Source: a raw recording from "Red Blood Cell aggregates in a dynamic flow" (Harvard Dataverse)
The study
The authors developed an automatic method to detect red blood cell aggregates in microfluidic flow. Human red blood cells in their own plasma are sheared by a co-flowing stream. The collection covers two samples (#6 at 23 °C, #11 at 37 °C), three hematocrits (5, 10, 15%) and five flow rates, with one recording each.

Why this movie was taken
It is one condition of that series: sample #11, 5% hematocrit, 37 °C, 35 µL/hr, listed shear rate 41.9/s. It is one of five plain greyscale originals; the other recordings carry the authors' size-coded detection overlay. Transmitted light, 20X, no stain. The two dark horizontal bands are the channel walls; entraining fluid is above, blood below. Flow is right to left (inferred from the images). 60 frames, 0.125 s apart as listed, 0 to 7.4 s (acquired at 160 frames/s, subsampled to 8/s). About 0.54 µm/pixel; cropped and downsized 2x. Cells move more than their own diameter between frames, so individuals may not be trackable. Motionless specks are probably dirt. Time since flow onset is unknown; no stimulus is recorded. Listed shear rates do not always follow nominal flow rate.

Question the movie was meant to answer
Under this flow condition, are the red cells single or grouped, what sizes are any groups, and how are they distributed in the blood layer over time?

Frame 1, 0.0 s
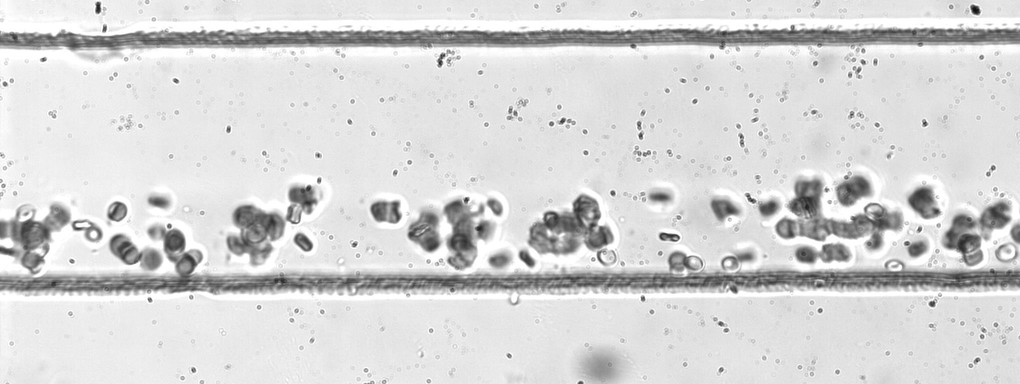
Human red cells, suspended in their own plasma at low hematocrit, travel along one wall while a cell-free stream above drags on them and shears the layer. Red cells are flexible biconcave discs without nuclei, and their haemoglobin and refractive index give the contrast here. In other work, plasma proteins, chiefly fibrinogen, draw the discs face to face into rouleaux, by bridging the membranes or by depletion, against the repulsion of their negatively charged surfaces. The bonds are weak and reversible, so aggregate size reflects a balance between adhesion and collisions that build groups and shear that pulls them apart. The experiment asks where that balance lies at 37 °C and a listed 41.9/s.

At this moment adhesion is holding many cells together. The cells occupy roughly the lower 50 µm of the channel, mostly in clusters about 30–60 µm across separated by nearly cell-free plasma, with singles and short stacks between them. Near the wall, a short stack shows the banding of discs joined face to face, while its larger neighbour is an irregular clump of discs seen at several angles. Some overlap may be cells at different depths, so clump membership is uncertain, and one frame cannot show whether groups are forming or breaking.

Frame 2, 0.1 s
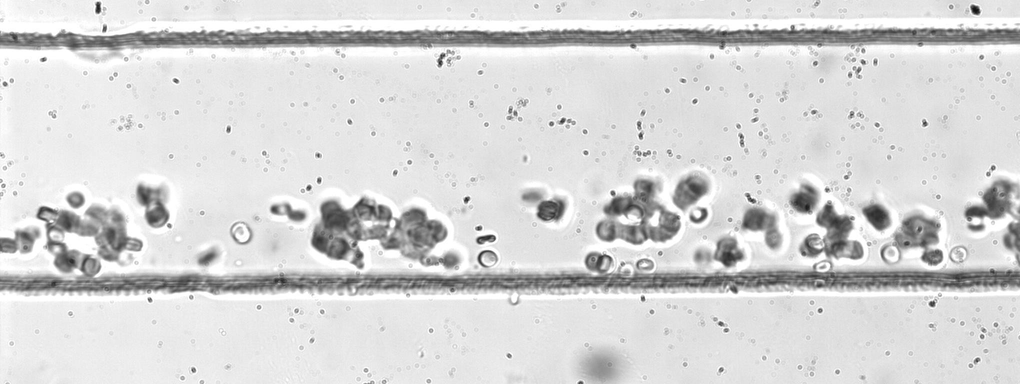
The red cells are still largely aggregated, and shear has probably just pushed two groups together. At the start two clumps stood about 25 µm apart along the layer; now one chain of lobes joined by narrower necks, about 70 µm long, lies where both should have arrived, and no separate clump remains between it and its neighbours. For that gap to close, the trailing clump must have moved about 20 µm further in the step than the leading one, as expected when fluid speed differs with height and depth. The outlines meet, but cells overlapping at different depths would look the same, so this is an encounter and not yet a bond.

Other clusters are open, with plasma gaps between short branches of cells, as expected when discs and stacks stick side to side as well as face to face. Between groups, the plasma carries a lone disc seen face-on, another nearly edge-on, and a pair joined end to end. The layer keeps its patchy make-up, so adhesion continues to withstand the shear in many groups. At the listed shear a freely tumbling clump could turn nearly half a revolution in 0.125 s, so its outline alone is a poor guide to whether it is the same one.

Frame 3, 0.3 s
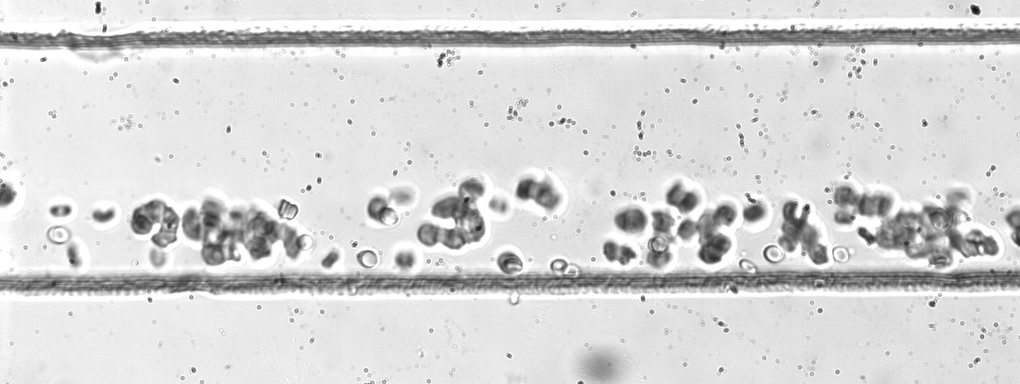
Shear is sorting the red cells by height while adhesion still carries groups along as units. Three face-on discs about 10 µm off the wall keep nearly the same spacing and advance roughly 60 µm, two flatter ones closer in go only about 40 µm, and a disc further out about 95 µm. They suggest a local gradient near 25/s, below the listed value.

The largest clump is probably the same one carried downstream and reoriented, still about 65–90 µm if its leading lobe is counted; a narrow strip of plasma now sets that lobe off, so part of the chain was probably only passing. A cell near its trailing edge now lags in clear plasma, which fits slower flow near the wall; it may never have been bound. A stack of three or four edge-on discs shows classic rouleau banding, so face-to-face bonding coexists with irregular clumps. Since tumbling and depth overlap change outlines, I cannot identify a definite break or merger.

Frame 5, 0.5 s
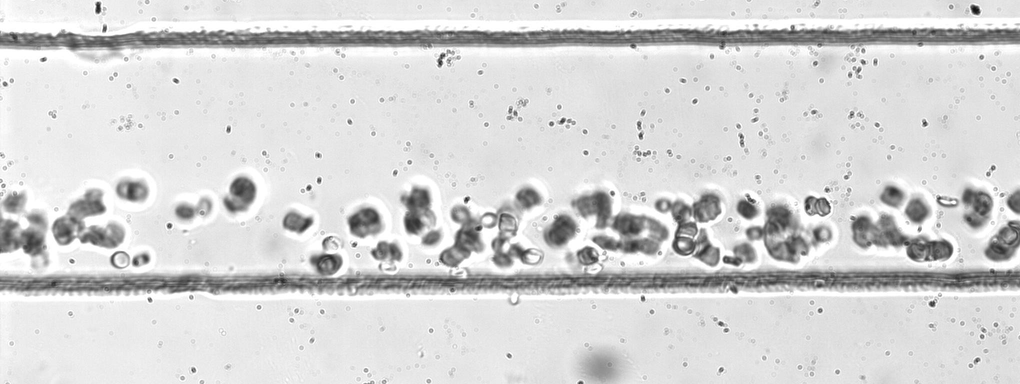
Red cells meet by overtaking one another, and here a meeting does not end in adhesion. Near the wall, a face-on disc starts about 20 µm behind a darker, tilted cell, draws level, and finishes about 11 µm ahead, both keeping steady speeds of roughly 0.52 and 0.40 mm/s. Their similar height off the wall suggests they travel at different depths and may never have touched. Depth therefore also affects speed, which makes my earlier 25/s gradient only rough.

Higher up, a small aggregate probably turns from lying along the flow to a compact, upright form without scattering, as expected if its bonds withstand the shear. A cell over a neighbouring cluster ends separated from it by plasma; release is possible, but so is earlier overlap in projection.

The largest clump has mostly flowed out of view. The smaller groups now filling the layer are largely newcomers, so they do not show that it broke up.

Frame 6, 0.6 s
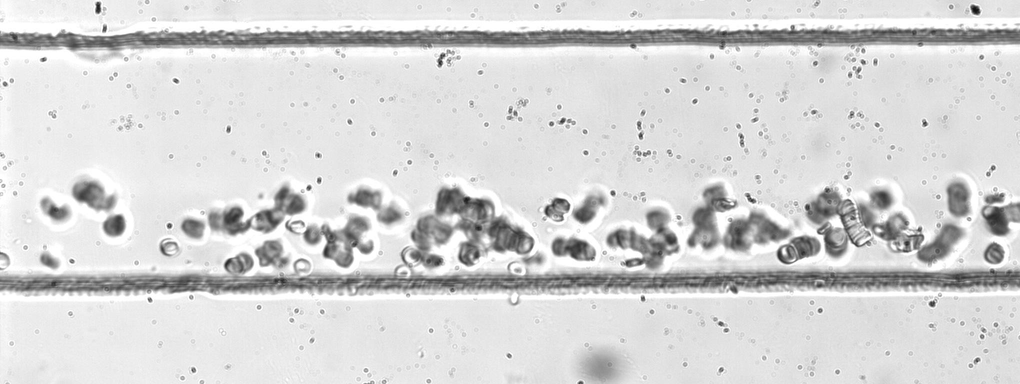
Shear is stripping away cells that merely pass beside an aggregate, while bonded stacks turn as units. A pale disc beneath a small three-lobed clump near the wall probably advances only about 45 µm while the clump goes about 60 µm, leaving it some 17 µm behind in clear plasma. The lag fits slower flow closer to the wall, so the disc was probably passing rather than bound. Just ahead, a face-on disc in front of darker cells is probably the short banded stack now seen side-on, a rouleau turned by shear that also acts through the depth.

A sharply focused rouleau of at least half a dozen discs, about 25 µm long, now stands nearly across the flow upstream. Its face-to-face bonds hold it intact in this position, though it may have formed before entering view. Irregular clumps up to about 60 µm persist, with no definite break or merger.

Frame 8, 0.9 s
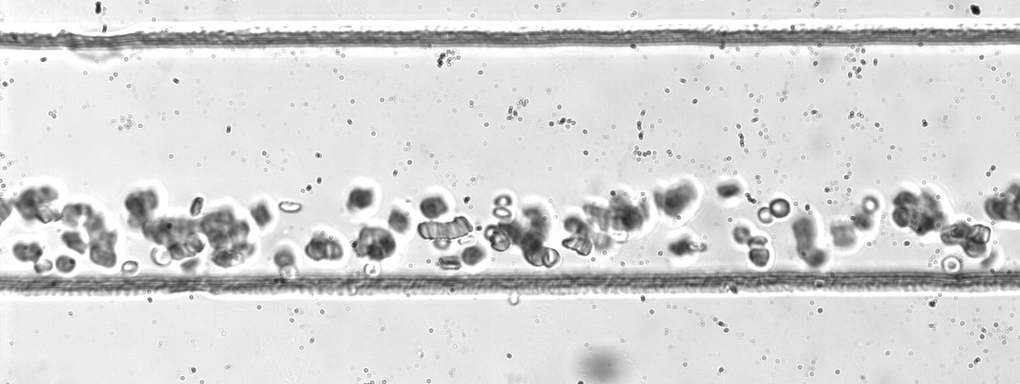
The long rouleau behaves as a bonded rod: shear rotates it instead of taking it apart. The stack that stood nearly across the flow is probably the one lying along the flow 0.125 s later. It moves about 107 µm in each step at roughly 25 µm off the wall and stays about 25–28 µm long with its banding visible. It turns roughly a quarter revolution in the first step, then stays nearly aligned in the second. That fits the known uneven tumbling of rods in shear, fast when crosswise and slow when aligned, and a local gradient of tens per second.

It also overtakes a short stack nearer the wall, probably the one seen just ahead of it earlier. The two crowd together midway, then the rouleau pulls about 55 µm ahead, apparently without bonding. Part of that crowded clump was therefore a passing encounter or depth overlap.

Irregular groups up to about 70 µm still coexist with single discs. Some may be overlapping neighbours, so I cannot infer growth.

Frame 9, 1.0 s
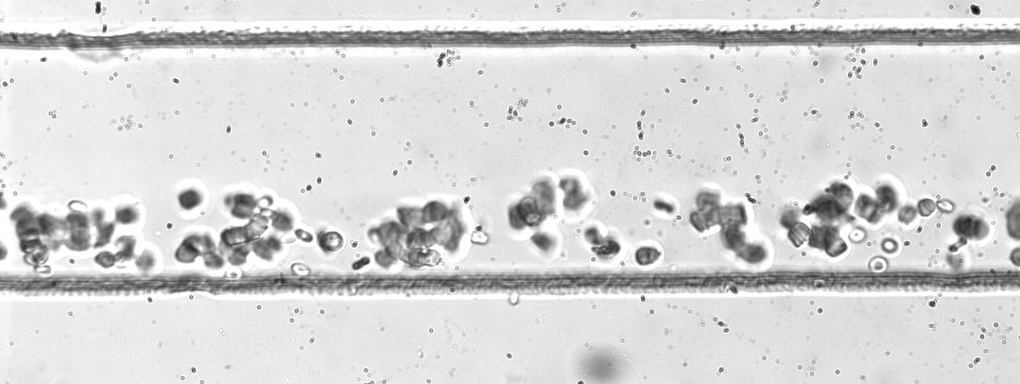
The long rouleau begins another tumble with its face-to-face bonds apparently holding. The banded stack now among other cells is probably the same one, still about 25–28 µm long after moving roughly 106 µm. It lay almost along the flow and is now tilted by about 30°, its upstream end raised. That is the direction expected when fluid farther from the wall moves faster and turns the rod as a unit.

The rouleau now appears embedded in a looser group, but its sharp outline against blurred neighbours suggests different depths, so contact is unproven. A dark cell ahead of it, although farther from the wall, probably advanced only about 90 µm. This supports a velocity difference through the depth as well.

The layer remains patchy: clusters roughly 40–65 µm long alternate with cell-poor plasma, with singles and a short stack near the wall. Such crowding could reflect adhesion, or overtaking cells seen in projection; I see no definite merger or break.

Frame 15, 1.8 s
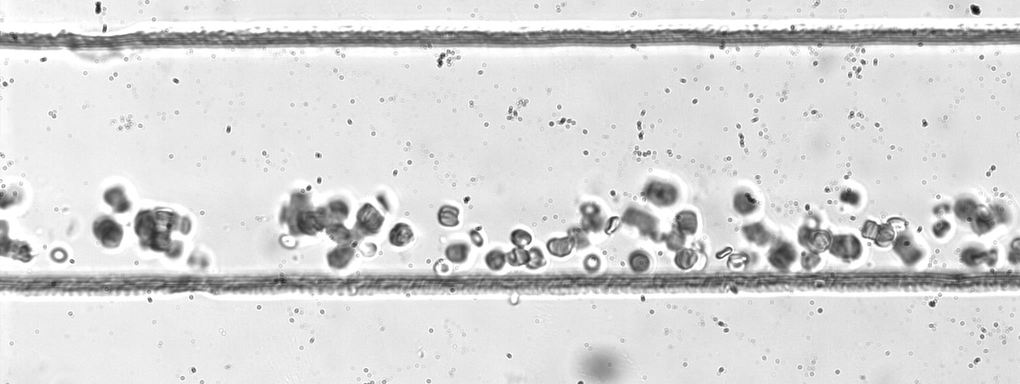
The long rouleau whips through the crosswise part of its tumble with its discs still bonded. By 1.1 s it has swung from about 30° with its upstream end raised to about 60° with its downstream end raised, roughly a quarter turn in 0.125 s. It remains about 27 µm long and clearly banded before leaving view. For a stiff rod of this shape, that turn implies about 20/s, supporting the earlier low gradient estimate.

Another banded stack probably crosses the field about 25 µm off the wall, curved at 1.3 s, straight at 1.4 s, and advancing roughly 105 µm in each step. The group around it shortens from about 65 µm at 1.4 s to about 40 µm at 1.5 s and 30 µm now. The first drop comes as a curved group at its leading end is no longer joined to it; the rest may be bonded cells rotating or folding together, but cells sliding past at other depths could look similar.

Behind it, a stretch of singles, pairs and short stacks has arrived from upstream, especially near the wall. Aggregation therefore varies along the layer; since these cells entered already dispersed, their arrival is not evidence that the earlier groups broke up.

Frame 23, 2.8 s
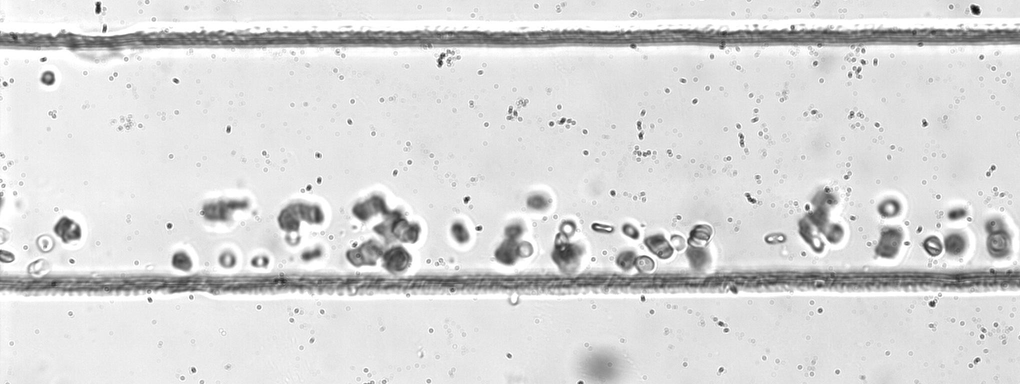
A lone cell appears to catch a stack from behind, the closest yet to an aggregation event. A thick, faintly banded stack about 33 µm off the wall travels at about 0.4 mm/s, while a thinner cell at the same height follows at about 0.55 mm/s. Their gap closes steadily from about 95 µm at 2.1 s to 24 µm at 2.6 s, and their outlines now meet end to end. Closure may slow in the last step, as a collision would predict. Similar blur suggests similar depth, but bonding is unproven.

Both are slower than the sharp rouleau nearer the wall, so my 0.3 s idea of sorting mainly by height was too simple: depth probably slows them.

A single cell crosses the entraining stream near the opposite wall at almost 1 mm/s, marking that faster flow and straying from the blood layer or arriving with the stream. The layer now carries more singles and smaller groups, up to about 40 µm, through replacement from upstream rather than demonstrated breakup.

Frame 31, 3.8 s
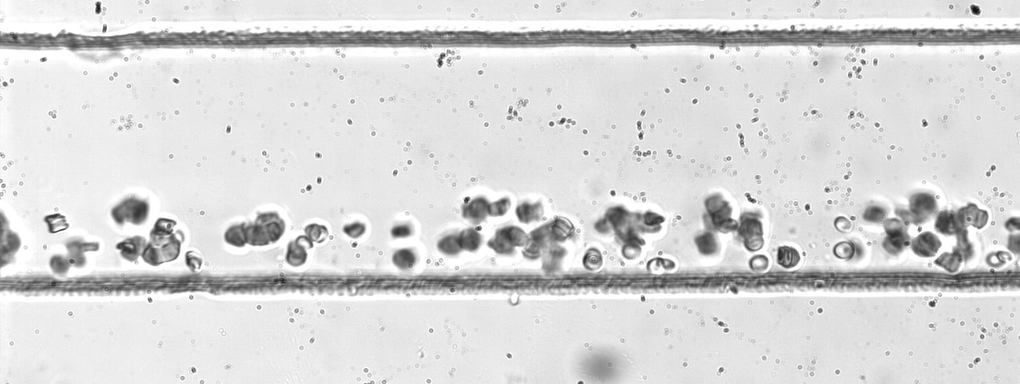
Red cells remain strongly grouped, and an elongated group probably tumbles without scattering. From 3.1 to 3.4 s, a blurred aggregate near the wall leans with its upstream end raised, stands upright, then leans with its downstream end raised, advancing about 30–35 µm each step. That is the rotation sense expected from shear. Its slow travel and blur suggest another depth; the branches seen when it was upright probably belong to faster cells passing by.

From 3.5 to 3.6 s a curved, banded rouleau about 30 µm long advances about 91 µm with its bend, showing that a stack need not be a stiff rod. Shear probably bends it, since cells can tilt and slide while bonded. A compact, horseshoe-shaped stack the same distance further downstream now is probably it folded, still in one piece.

The possible docking at 2.8 s remains unresolved: the pair still seems together at 2.9 s, but a following clump may overlap it. Groups of about 65–70 µm have since arrived from upstream alongside singles, so the larger sizes do not demonstrate growth here.

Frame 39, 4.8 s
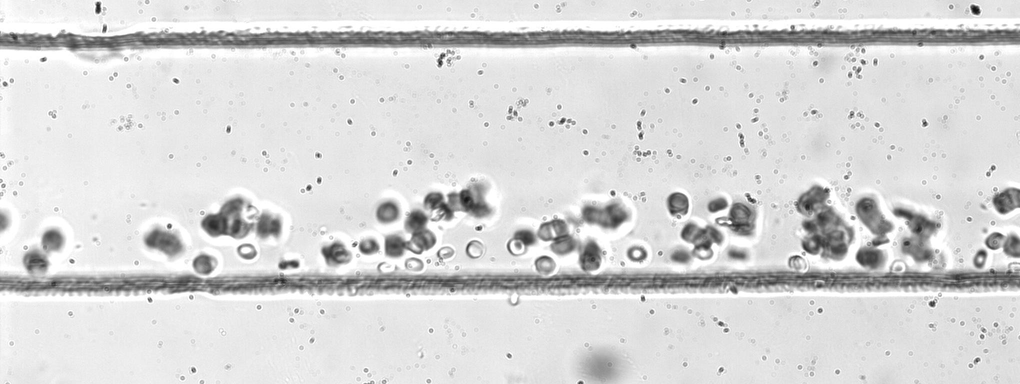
Shear appears to part one crowd of red cells while another travels as a unit, a useful test of bonding. The tall clump entering at 4.3 s, about 55 µm long, probably becomes, by 4.4 s, an upper group leading and a lower chain trailing, with a narrow strip of plasma between them. Weak bonds may have failed, but cells merely overlapping at different heights and depths, or newcomers from upstream, could look the same.

By contrast, the upright clump about 40 µm tall now near the upstream end probably entered at 4.6 s and has moved about 75 µm without being smeared out. At the gradients estimated earlier, unattached cells across that height would string out by tens of micrometres, so adhesion probably holds it.

Two lone discs near the wall stay single from 4.1 to 4.4 s, at roughly 0.35 and 0.42 mm/s, the follower closing from about 73 to 55 µm. The layer remains mixed: groups of roughly 30–60 µm beside singles.

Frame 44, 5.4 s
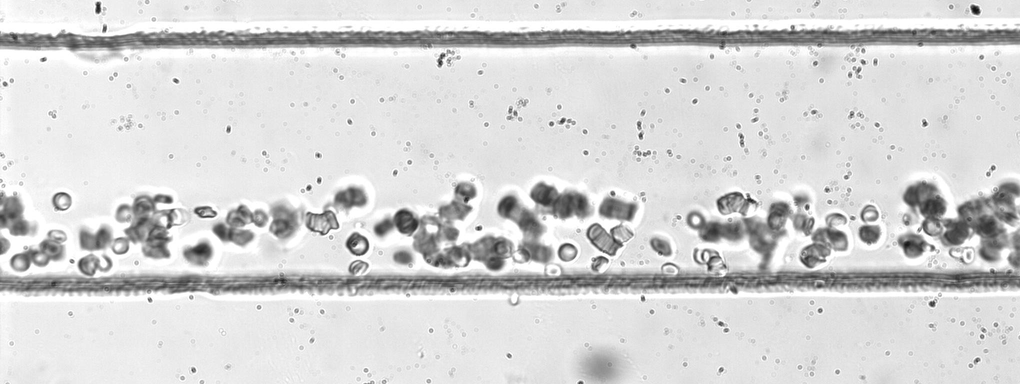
Red cell stacks flex under shear without coming apart, the clearest evidence yet that face-to-face bonds let discs tilt and slide. A sharp, nearly flow-aligned rouleau about 28 µm long at 4.9 s is probably the hooked, more upright stack at 5.0 s, and still looks banded at 5.1 s beside a blurred group. It keeps about 38 µm off the wall and advances roughly 142 µm per step, which supports the match. This strengthens my 3.8 s guess that rouleaux bend.

A shorter stack at similar height moves about 122 µm per step from 5.1 s. Its end disc hinges outward at 5.3 s, yet the stack is still compact and banded now, so tilting need not mean detachment. The speed difference again implies different depths.

A denser stretch has meanwhile arrived: branching crowds reach about 90 µm, though blurred and sharp cells within them show that some links are only overlap. Their arrival reflects uneven supply, not demonstrated growth.

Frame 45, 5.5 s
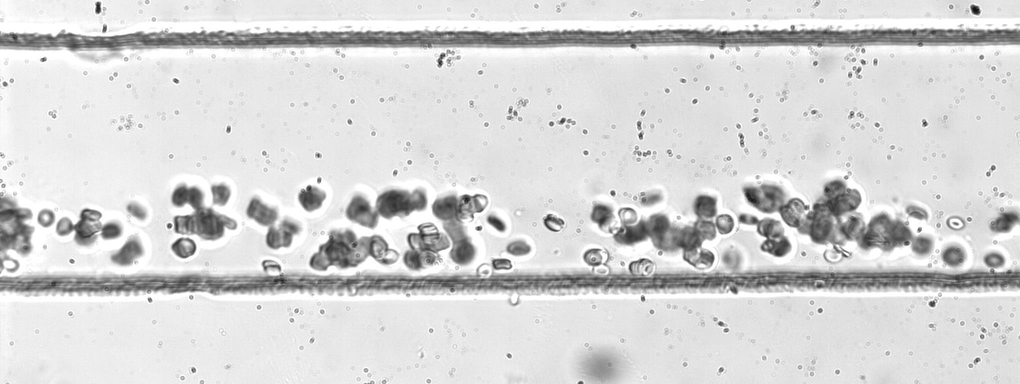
The dense crowds hold together better than their ragged outlines suggest, while faster stacks pass them at other depths. The branching crowd upstream spans about 85 µm. Its leading lobe, about 43 µm off the wall, probably advances 84 µm, and its lower cells, about 16 µm off the wall, about 72 µm. At the gradient I estimated earlier, free cells over that height should separate by tens of micrometres. Adhesion may hold the crowd together, but a flatter velocity profile at its depth could do the same.

The short stack followed since 5.1 s stays compact after another 122 µm step, gaining about 40 µm on the blurred groups. Its new neighbours are therefore probably not bonded to it.

Close to the wall, two discs keep together over about 65 µm, one probably turning edge-on. Downstream, a crowd now shows plasma gaps between smaller groups, which could be separation or the end of overlap. The singles trailing the upstream crowd have only just entered, so they are not evidence of shedding.

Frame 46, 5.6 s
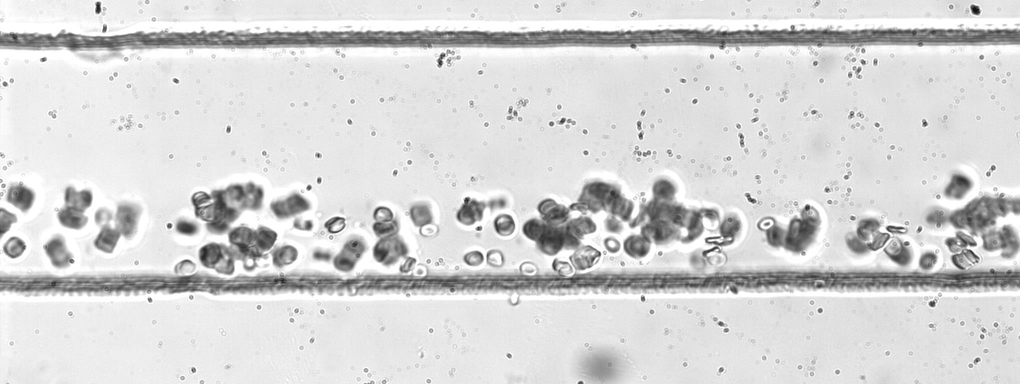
Shear crowds red cell groups together by letting faster ones catch slower ones. The leading lobe of the dense upstream crowd, about 42 µm off the wall, probably advances 86 µm, while the crowd ahead, lower in the layer, goes only about 55–65 µm. Their outlines now meet in a mass about 110 µm long. Some could bond, but sharp and blurred cells mixed together suggest overlap in depth, so this is an encounter rather than demonstrated growth.

Within the upstream crowd, a lower clump about 15 µm off the wall probably advances only 73 µm and slips back from beneath the leading lobe. That weakens my 5.5 s suggestion that adhesion holds the whole crowd together; its upper lobes may be bonded while lower cells slide past.

Against the wall, an edge-on cell passes a paler disc, moving roughly 49 µm against 34 µm. The disc lies closer to the wall, where flow is slower, and their brief proximity evidently leaves no lasting bond.

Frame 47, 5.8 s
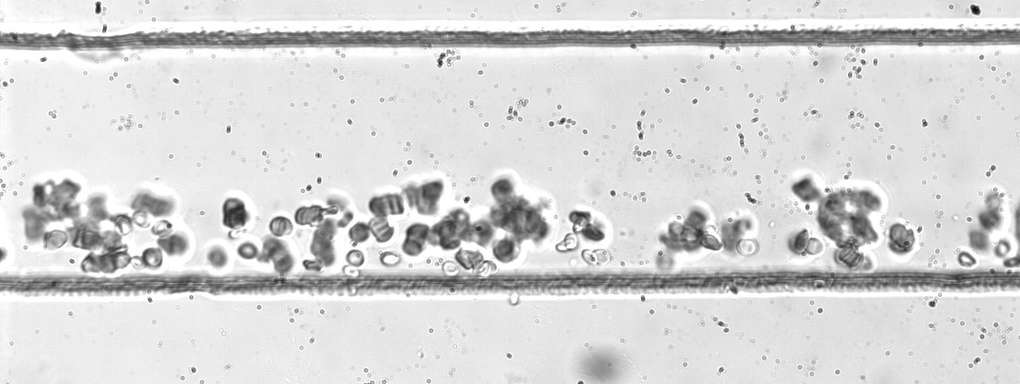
Shear keeps rearranging the 110 µm mass of red cells, which supports reading it as an encounter rather than a new aggregate. Banded stacks high in the mass probably advance about 90–100 µm while the lower crowd ahead goes only about 60 µm, so the stacks now lie above and partly in front of it, against clear plasma. Their match is tentative because they changed orientation.

The blurred rear clump holds together better. Its top cell moves about 85 µm and the dark disc about 30 µm beneath it about 69 µm, a far smaller difference than a 20–25/s gradient would give free cells. Bonds may be turning the clump as a unit, though slower shear at its depth would look similar.

Beside the wall, a wrinkled stack moves about 61 µm and overtakes a paler folded cell closer in, which moves about 40 µm. They had been touching in projection and still nearly do, but in reversed order, so no firm bond formed.

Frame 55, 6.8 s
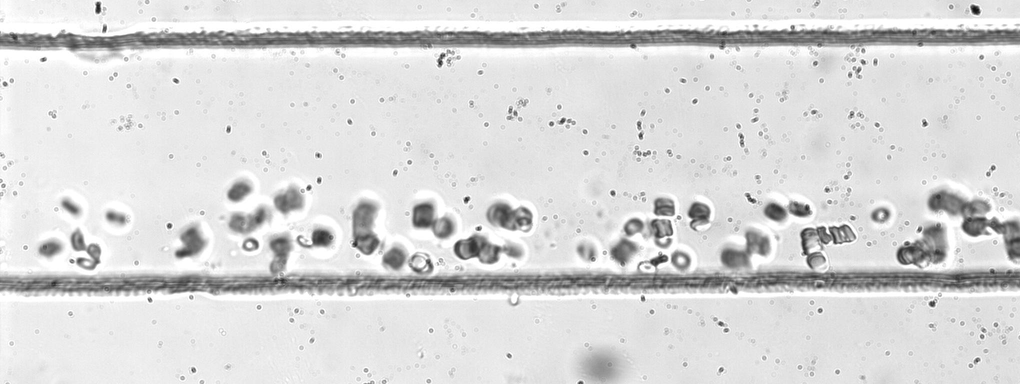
Adhesion holds the core of a second blurred clump, the one following the 110 µm mass, through repeated shear, while a cell at its upper edge escapes. From 5.8 to 6.3 s, what is probably the same core advances 75–90 µm per 0.125 s, staying roughly 30–45 µm long. Free cells in the gradient estimated earlier would have strung out over hundreds of micrometres, so this strengthens the case for bonding, although shear at its depth may be weaker. Its top cell, touching it at 5.8 s, probably moves 90–100 µm per step and is about 65 µm ahead of its centre by 6.3 s. It was either released or only overlapping.

In the mass itself, the rear clump keeps its own top cell until it leaves view after 6.1 s, having probably passed over the slower crowd beneath, which now trails it.

Near the wall, a sharp short stack stays intact for 0.5 s at about 0.5 mm/s. A faster clump passes over it between 6.1 and 6.4 s without collecting it.

By 6.8 s the dense crowds have flowed out, and singles and short stacks have replaced them. One zigzag rouleau lies against an upright stack, a possible end-to-side branch. The smaller sizes reflect uneven supply, not demonstrated breakup.

